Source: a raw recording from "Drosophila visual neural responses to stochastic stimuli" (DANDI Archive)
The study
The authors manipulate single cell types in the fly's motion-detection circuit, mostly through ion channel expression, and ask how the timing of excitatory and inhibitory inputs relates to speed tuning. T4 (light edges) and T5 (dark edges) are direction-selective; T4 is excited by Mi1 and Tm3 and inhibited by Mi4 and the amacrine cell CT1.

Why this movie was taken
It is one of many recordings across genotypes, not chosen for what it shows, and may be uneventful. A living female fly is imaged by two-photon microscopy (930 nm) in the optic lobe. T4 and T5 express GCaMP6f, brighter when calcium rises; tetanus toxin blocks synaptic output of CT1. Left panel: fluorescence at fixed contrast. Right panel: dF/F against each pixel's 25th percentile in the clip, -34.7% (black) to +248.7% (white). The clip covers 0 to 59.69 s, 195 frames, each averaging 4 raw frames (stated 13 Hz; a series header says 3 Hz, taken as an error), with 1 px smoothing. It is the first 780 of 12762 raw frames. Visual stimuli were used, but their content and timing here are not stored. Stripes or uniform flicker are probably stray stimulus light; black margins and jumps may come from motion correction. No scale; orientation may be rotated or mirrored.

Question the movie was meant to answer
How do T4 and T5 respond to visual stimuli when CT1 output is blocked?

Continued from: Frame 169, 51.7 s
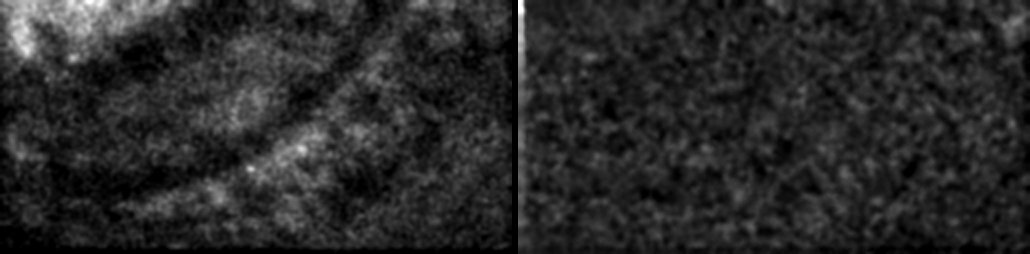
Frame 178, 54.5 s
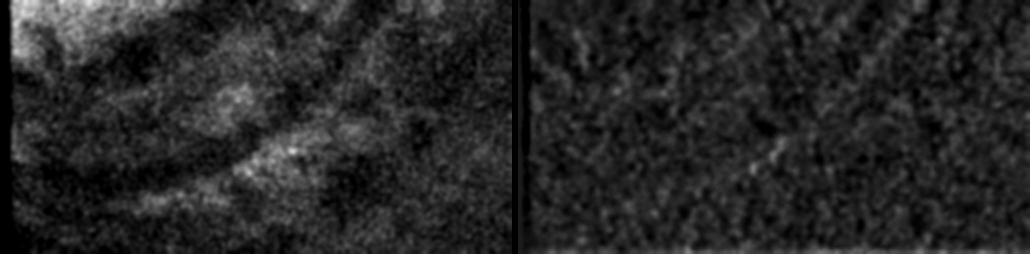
T4 and T5 hold their calcium baseline through 54.2 s, and the change at 54.5 s is more likely brain movement than a third response. Until then dF/F is even grain, including over the band that carried both rises. At 54.5 s, a short raised streak with a dark spot beside it appears on the oblique strip's upper edge, and fainter lines follow its upper continuation and the edge of the brightest neuropil, just as the motion-correction margin widens. Wide-field motion could excite a whole direction layer, but calcium should then fill the layer's interior rather than trace several borders at once. A small response under the streak remains possible, and persistence after realignment would test it.

The corner patch at 51.7 s was gone by 52.3 s although the margin hardly moved, so a passing depth change or noise now fits it better than sideways entry of tissue. The cells still show no spontaneous broad activity without CT1 output.

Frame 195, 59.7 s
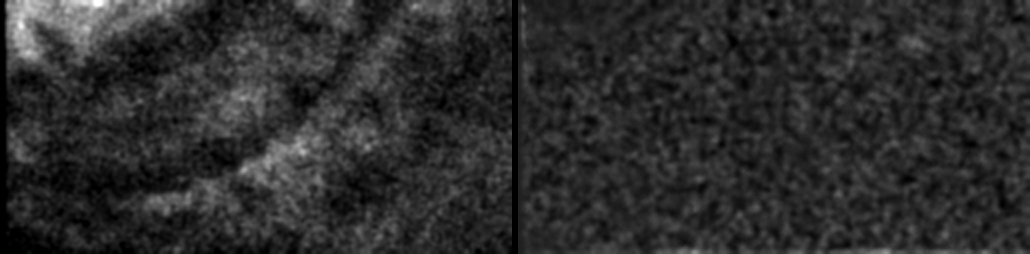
A small group of T4 or T5 processes carries a third, weaker calcium rise near the end of this otherwise quiet interval. The streak on the oblique strip at 54.5 s and the fainter border lines are gone by 55.4 s, which supports displaced neuropil. At 57.2 s, dF/F is raised by about 24% in a dim part of the band above the strip, away from its bright middle and at a site active in both earlier rises. It holds that level for about a second, six times the site's usual scatter, while the motion-correction margin changes, and has faded by 58.2 s. A lone spot near the strip's upper continuation at 59.7 s cannot be tested, because the clip ends.

The even field-wide glow returns at about 57.2 s and is still climbing at the end. Its onsets at 8.3, 32.9 and 57.2 s, each within about 0.3 s of a local rise, strongly suggest a repeating stimulus that excites the same processes. The responses shrink across repeats, perhaps through adaptation, a changed stimulus or altered focus.

Over the minute, T4 and T5 answered each brightening briefly and stayed mostly silent otherwise. CT1 block therefore need not cause sustained activity. Whether it alters direction selectivity or speed tuning requires stimulus records and control flies.

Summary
T4 and T5 detect the direction of brightening and darkening edges by combining excitation and inhibition that reach their dendrites from offset points with different timing. CT1 normally supplies part of that inhibition; here tetanus toxin should block its output. GCaMP6f reported three brief, local calcium rises in the band above the oblique strip. The first began at 8.3 s, occupied the band's middle at 8.6 to 9.2 s, covered about a tenth of the field at its peak and was nearly gone by 10.5 s. The second ran from 32.9 to 34.8 s. The third, at 57.2 to 57.8 s, was confined to one site, about 24% above the field and clearly above its noise. Each began within about 0.3 s of a field-wide glow that rose equally in dim and labelled tissue, probably stray display light. The glow stayed up until about 21.5 s and 45.5 s, then faded over four to five seconds, while local activity had ended long before. The cells therefore probably answered changing light rather than its level, with adapting excitation and remaining inhibition restoring quiet. Most other changes, such as paired dark and raised edges at 5.2 and 20.3 s, fit brain movement.

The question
The movie answers the question in part. With CT1 output presumably blocked, T4/T5 processes can rest near baseline, respond locally at probable stimulus onsets (8.3, 32.9 and 57.2 s), and return to local quiet within about two seconds while light continues. Sustained, widespread activity is therefore not an inevitable result of the block. The stimulus pattern is not stored, so a visual trigger is inferred from timing. Three other recordings show field-wide brightening at about the same onsets, including a genetic control, whose responses are larger and also occur as the light fades; the two other CT1-blocked flies respond more widely too. The weak response here may thus reflect this fly, plane or receptive-field position rather than CT1 block. Direction selectivity and speed tuning cannot be judged, nor can T4 be separated from T5. Resting calcium relative to normal is hidden by the dF/F baseline. Matched control planes and confirmation of the block are needed.

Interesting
1. The same band responded at all three light onsets, about 24.5 s apart, and one dim site took part each time. This fits a repeated stimulus in its receptive fields. Confidence is high for the shared timing and moderate for the visual cause. Logged stimuli and recordings in darkness would test this. The response shrank with repetition, which could be adaptation, a changed stimulus or drift in depth; randomised repeats would separate these.

2. These processes responded as light came on but not visibly as it faded (21.5 to 26 s and 45.5 to 50 s). The band may be mainly T4, or the fading too slow or badly placed to drive T5. Confidence is high for the absence, low for the explanation. Separate T4 and T5 drivers with moving light and dark edges would test it.

3. During the first rise, the strongest signal shifted from the band's lower edge to its middle, with late foci at both ends near 9.8 s. The second rise did not repeat this order. An edge crossing columns could still contribute, as could separate inputs or drift in depth. Confidence in a sweep is low. Receptive-field mapping with faster volumetric imaging could distinguish these.

